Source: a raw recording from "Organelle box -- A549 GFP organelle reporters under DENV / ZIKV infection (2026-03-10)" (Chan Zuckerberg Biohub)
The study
An imaging collection of live A549 human lung adenocarcinoma cells, each well carrying one GFP-tagged organelle marker (NPM1, H2BC21, ACTB, SLC3A2 or G3BP1). Cells were left uninfected (two replicate wells) or infected with dengue or Zika virus, and imaged in 3D every 6 h on a spinning-disk confocal.

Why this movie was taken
It is one of 16 Zika fields from well D2 with this marker; dengue (well C2) and uninfected (wells A2, B2) fields share the layout and fixed contrast. It was not chosen for any event. Left panel: GFP-tagged H2BC21, a chromatin marker, as a maximum projection that may not span the cells' whole depth (gamma 0.7; brightest parts can saturate). Right panel: label-free phase reconstructed from brightfield, one plane of the same field. Scale 0.353 µm per pixel. Only 4 frames, at 0, 6, 12 and 18 h after the first frame; filming began a few hours after virus was added, exact delay and dose not given. No channel reports which cells are infected. Cells can move, divide or detach unseen between frames. Bleaching, drift and focus are uncorrected. Fields of one well may overlap and are not independent replicates.

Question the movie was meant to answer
In a well given Zika virus, do chromatin appearance, nuclear shape, cell number or cell shape change over 18 h, and if so how?

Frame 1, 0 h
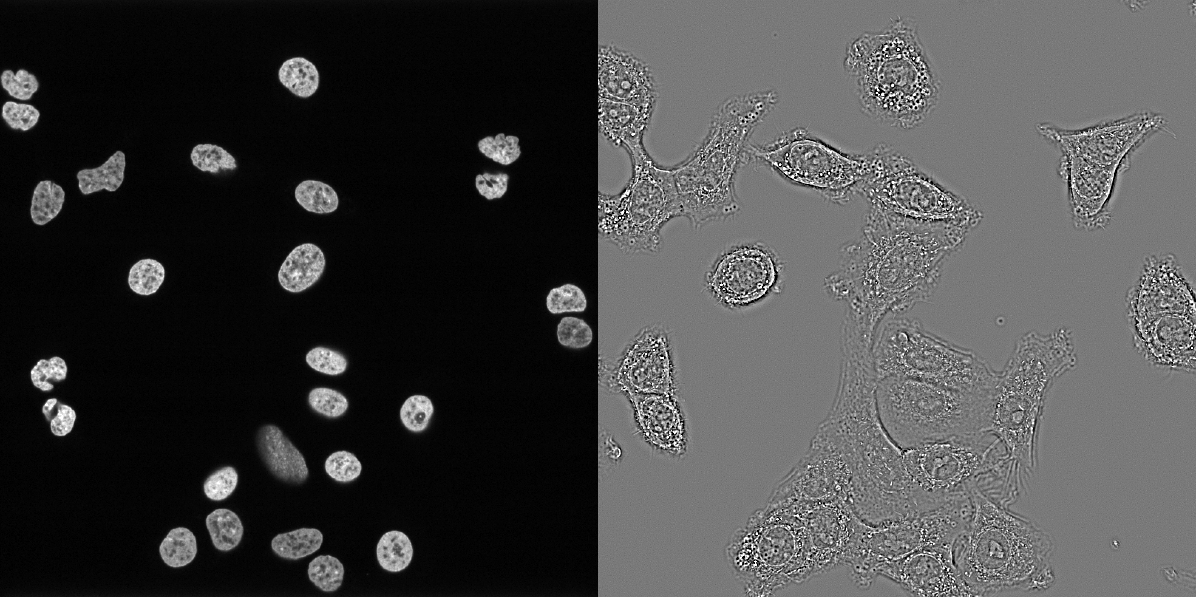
These A549 lung carcinoma cells package their DNA around histones, and GFP-tagged H2BC21, an H2B, reports where that chromatin lies. Dense chromatin is bright, while nucleoli, where ribosomes are made, exclude it and appear as dark holes. Zika virus is known to copy its RNA in the cytoplasm on remodelled ER membranes, so any effect on chromatin would probably be indirect, through stress, cell-cycle changes or death, or through viral proteins such as NS5 that enter the nucleus. The experiment asks whether such effects emerge over 18 h.

For now the population looks alive and mostly in interphase. About 26 nuclei are visible, most of them smooth ovals with fine chromatin texture and clear nucleoli, and none shows a metaphase plate or shrunken, uniformly condensed chromatin. Most cells are attached and spread, some in a loose island and others alone; one compact, rounded cell still has an interphase nucleus. Several nuclei lie in close pairs, some lobed, probably sisters from recent divisions; one lobed pair shares a single triangular outline, suggesting a binucleate cell. The large, blurred, dim nucleus in a very flat cell may lie partly outside the projected depth, so its dimness need not mean altered chromatin. Nothing here identifies infected cells, and irregular nuclei also occur in uninfected A549 cultures.

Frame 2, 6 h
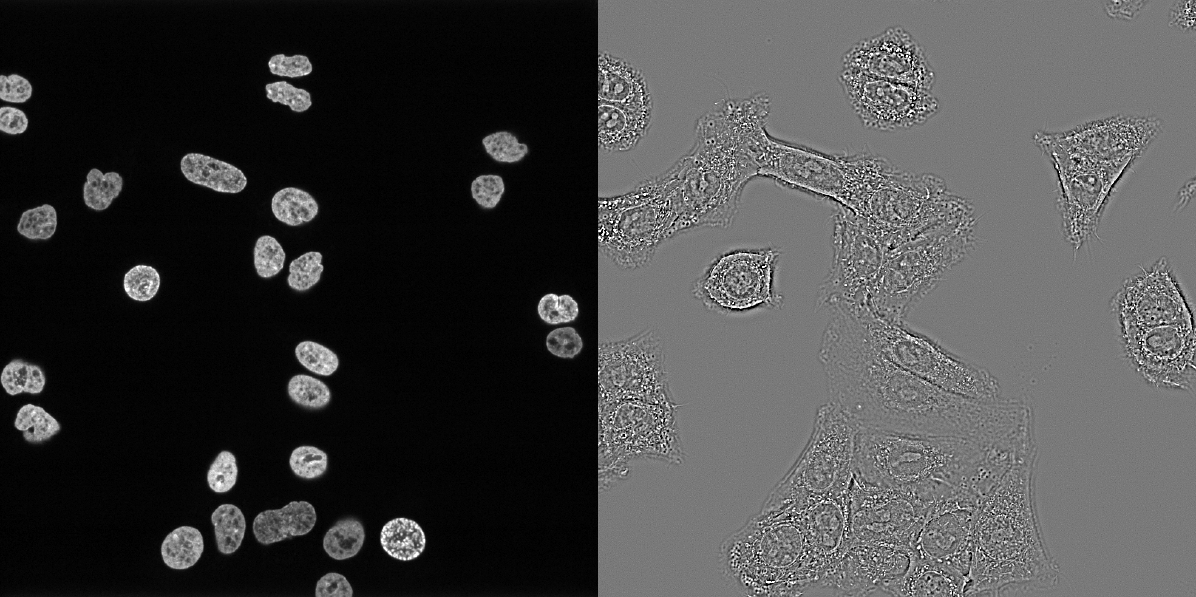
The population is still cycling and spreading, so virus exposure has not visibly stopped division across this field. The compact cell at the top, with one nucleus at 0 h, is now two abutting halves with a nucleus each. In the central island, one large nucleus appears to have been replaced by two smaller ones. Both probably passed through mitosis unseen. Yet only about 27 nuclei are visible, one fewer than those divisions predict; one in the lower island may have moved out of view, left the projected depth or been lost unseen.

The lobed pair at the left edge now has larger, less compact nuclei in flatter cells, supporting recent sisters re-expanding in early G1. The isolated rounded cell has begun to spread.

One round nucleus in the lower island now has bright, granular chromatin while its cell stays spread. This is probably prophase, though stress-related condensation is possible. No nucleus shows the shrunken, uniformly condensed or fragmented chromatin of late apoptosis, and infection status remains unknown.

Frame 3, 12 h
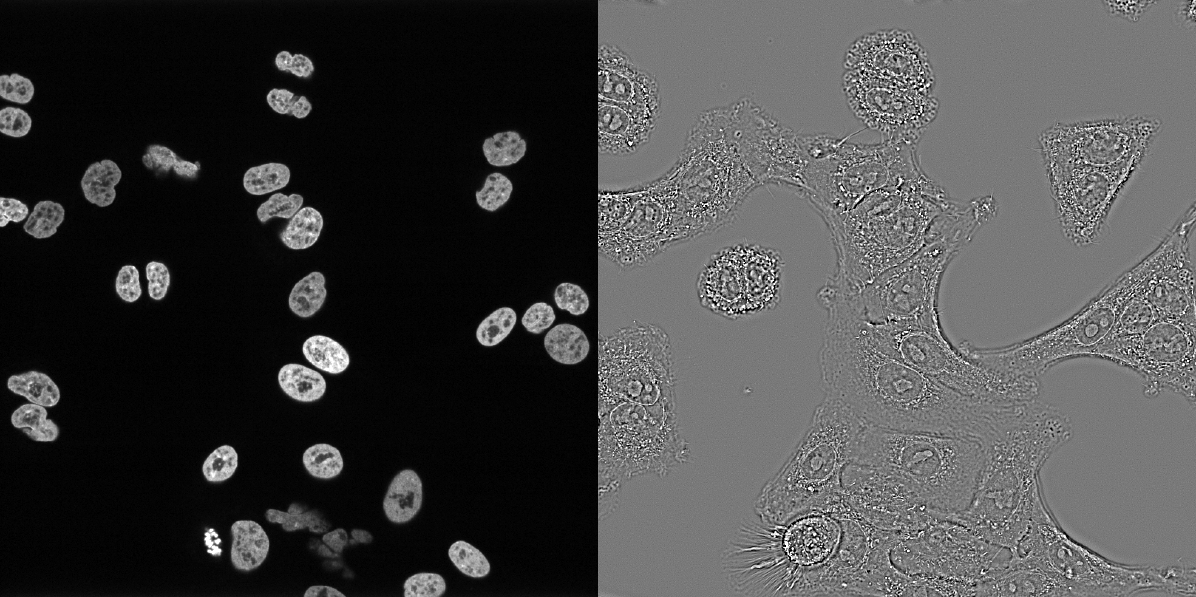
Cells are still dividing: about 34 nuclei are visible, up from 27, though some probably arrived by migration. The isolated cell that had begun to spread has rounded and now holds two smaller, facing interphase nuclei, fitting recent division. In the lower island, one rounded cell keeps radiating retraction fibres, and its H2B is compacted into a bright, clumpy central bar. This fits prometaphase or metaphase better than apoptosis. The granular nucleus is gone; two smooth nuclei nearby may be its daughters, supporting but not proving prophase. At the right edge, four nuclei lie where two were, in cells that have spread as far as the island.

Nuclear shape is becoming less regular in some cells. Dim, multilobed clusters lie in very flat cytoplasm at two sites low in the island, where the large peanut-shaped nucleus and a smooth neighbour lay, and at a third in the upper bridge, beside which a curved, indented nucleus has also appeared. Nuclei may have re-formed in lobes after a mitosis we did not see, with or without missegregation, or interphase nuclei may have been deformed. The top pair has become more pinched. In other work, Zika replication vesicles gather on one side of the A549 nucleus inside a microtubule cage (PMC13288479), which might press on it. Yet about a third of nuclei now have irregular outlines both here and in uninfected wells of this experiment, so these shapes do not identify infection.

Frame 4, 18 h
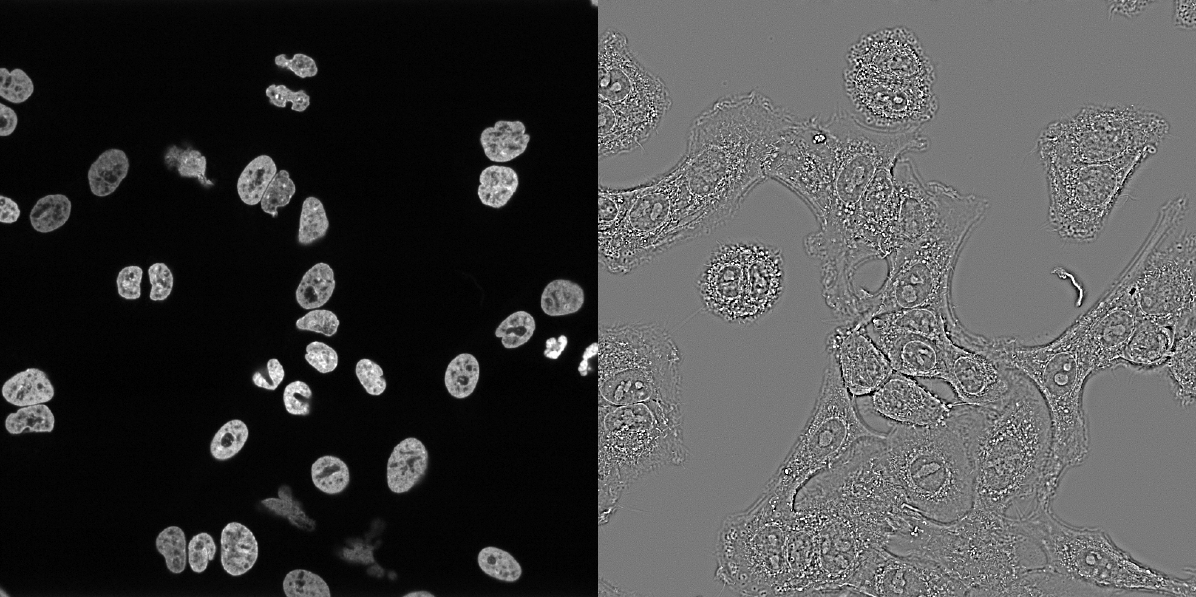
The population is still proliferating at 18 h, with about 39 nuclei visible against 34, though migration may contribute. In the central island, four smaller nuclei lie in compact cells where two bright ones sat. Together they carry about the same H2B signal as those two, so they are probably the daughters of both. Two are deeply cleft, as early-G1 nuclei can be; a fifth, dimmer and indented nucleus beside them has no clear origin. In the lower island, two smooth nuclei replace the clumped chromatin bar, strongly favouring mitosis over apoptosis for that cell. Near the right edge, two small, intensely bright chromatin masses about 12 µm apart are most probably telophase or early-G1 sisters, since one of the four nuclei there is gone, although apoptotic condensation is possible.

The isolated cell's two nuclei remain in one rounded outline, now notched where they face each other. Binucleation is possible, but so are tightly adhering sisters, because a narrow seam lies between the nuclei. The top pair is more deeply pinched, perhaps pressed by centrosomal, Golgi or virus-remodelled ER membranes. In contrast, the triangular cell's nuclei have become larger and rounder, and one of the left lobed pair has smoothed while its sister keeps a notch. The multilobed clusters persist at all three sites, and the curved nucleus in the upper bridge is now lobed and blebbed. With no widespread cell loss, and similar growth and irregular nuclei in uninfected fields, nothing here can be assigned to Zika.

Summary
These A549 cells keep their DNA wrapped around histones; H2B-GFP shows that chromatin, with nucleoli as dark gaps. Division condenses it, and daughter nuclei then re-expand, some rounding up and others staying cleft. At 0 h about 26 nuclei were visible, all apparently in interphase. By 6 h the top cell and one island cell had probably divided, while another nucleus had granular, prophase-like chromatin. At 12 h about 34 nuclei were visible; one rounded cell with retraction fibres held a clumped chromatin bar, probably mitotic, and two smooth nuclei lay there at 18 h. The isolated rounded cell acquired two nuclei by 12 h and kept them in one outline. Dim, multilobed chromatin appeared at three sites at 12 h and persisted. By 18 h about 39 nuclei were visible, some probably immigrants, and two bright central nuclei had been replaced by four small ones with about the same total H2B signal. Cells had spread into a more connected sheet, with paired compact cells remaining apart. Widespread condensation or detachment was not seen; small, bright paired masses near the right edge were most probably late mitotic.

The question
Within this field, yes, but not in a way that points to Zika. Visible nuclei rose from about 26 to 27, 34 and 39 (0, 6, 12, 18 h), a 1.5-fold rise through probable division plus migration; four uninfected fields from two wells rose 1.2- to 1.8-fold. Most chromatin stayed finely textured with clear nucleoli, with transient condensation in a few cells, as in uninfected mitoses. Irregular nuclear outlines rose from under a tenth at 0 and 6 h to about a third at 12 and 18 h, but uninfected fields also rose, to roughly 30–45% at 18 h. Cells covered more of the field in both conditions. No Zika effect can be separated from ordinary growth here, though a small one could be missed: infected cells are unmarked, fields of one well are not independent, and many nuclei lie partly outside the projected depth. The absence of mass death says little, since wild-type A549 cells kept their confluency for six days after low-dose Zika in other work (PMC7349056).

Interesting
1. Dim, multilobed chromatin lies in very flat cells at three sites, two low in the island and one in the upper bridge, at 12 and 18 h. Lobed re-forming after mitosis, failed chromosome segregation, or envelope damage or deformation are all plausible; depth may exaggerate the dimness. Uninfected fields also contain dim, lobed nuclei, some after ordinary mitoses, though few look as fragmented. Confidence in cause: low. Test with lamin and cGAS labelling, full z-stacks and minutes-scale imaging.

2. Several paired nuclei stay together for hours, and those in the top pair grow more pinched while the triangular cell's nuclei enlarge and round up. The triangular and isolated cells may be binucleate, but a shared outline does not prove it: the top pair's boundary, clear at 6 h, is hard to see later. Cytokinesis may fail, or sisters may simply adhere. Confidence: low to moderate for binucleation, low for a viral role. Test with membrane and ER labels, plus viral envelope or NS3 staining at the endpoint.

3. By 12–18 h, cells from the right connect with the island, and smooth concave margins span the gaps. Contractile actin arcs may hold these edges under tension. Confidence: moderate. Test with F-actin imaging, laser cutting or myosin inhibition.

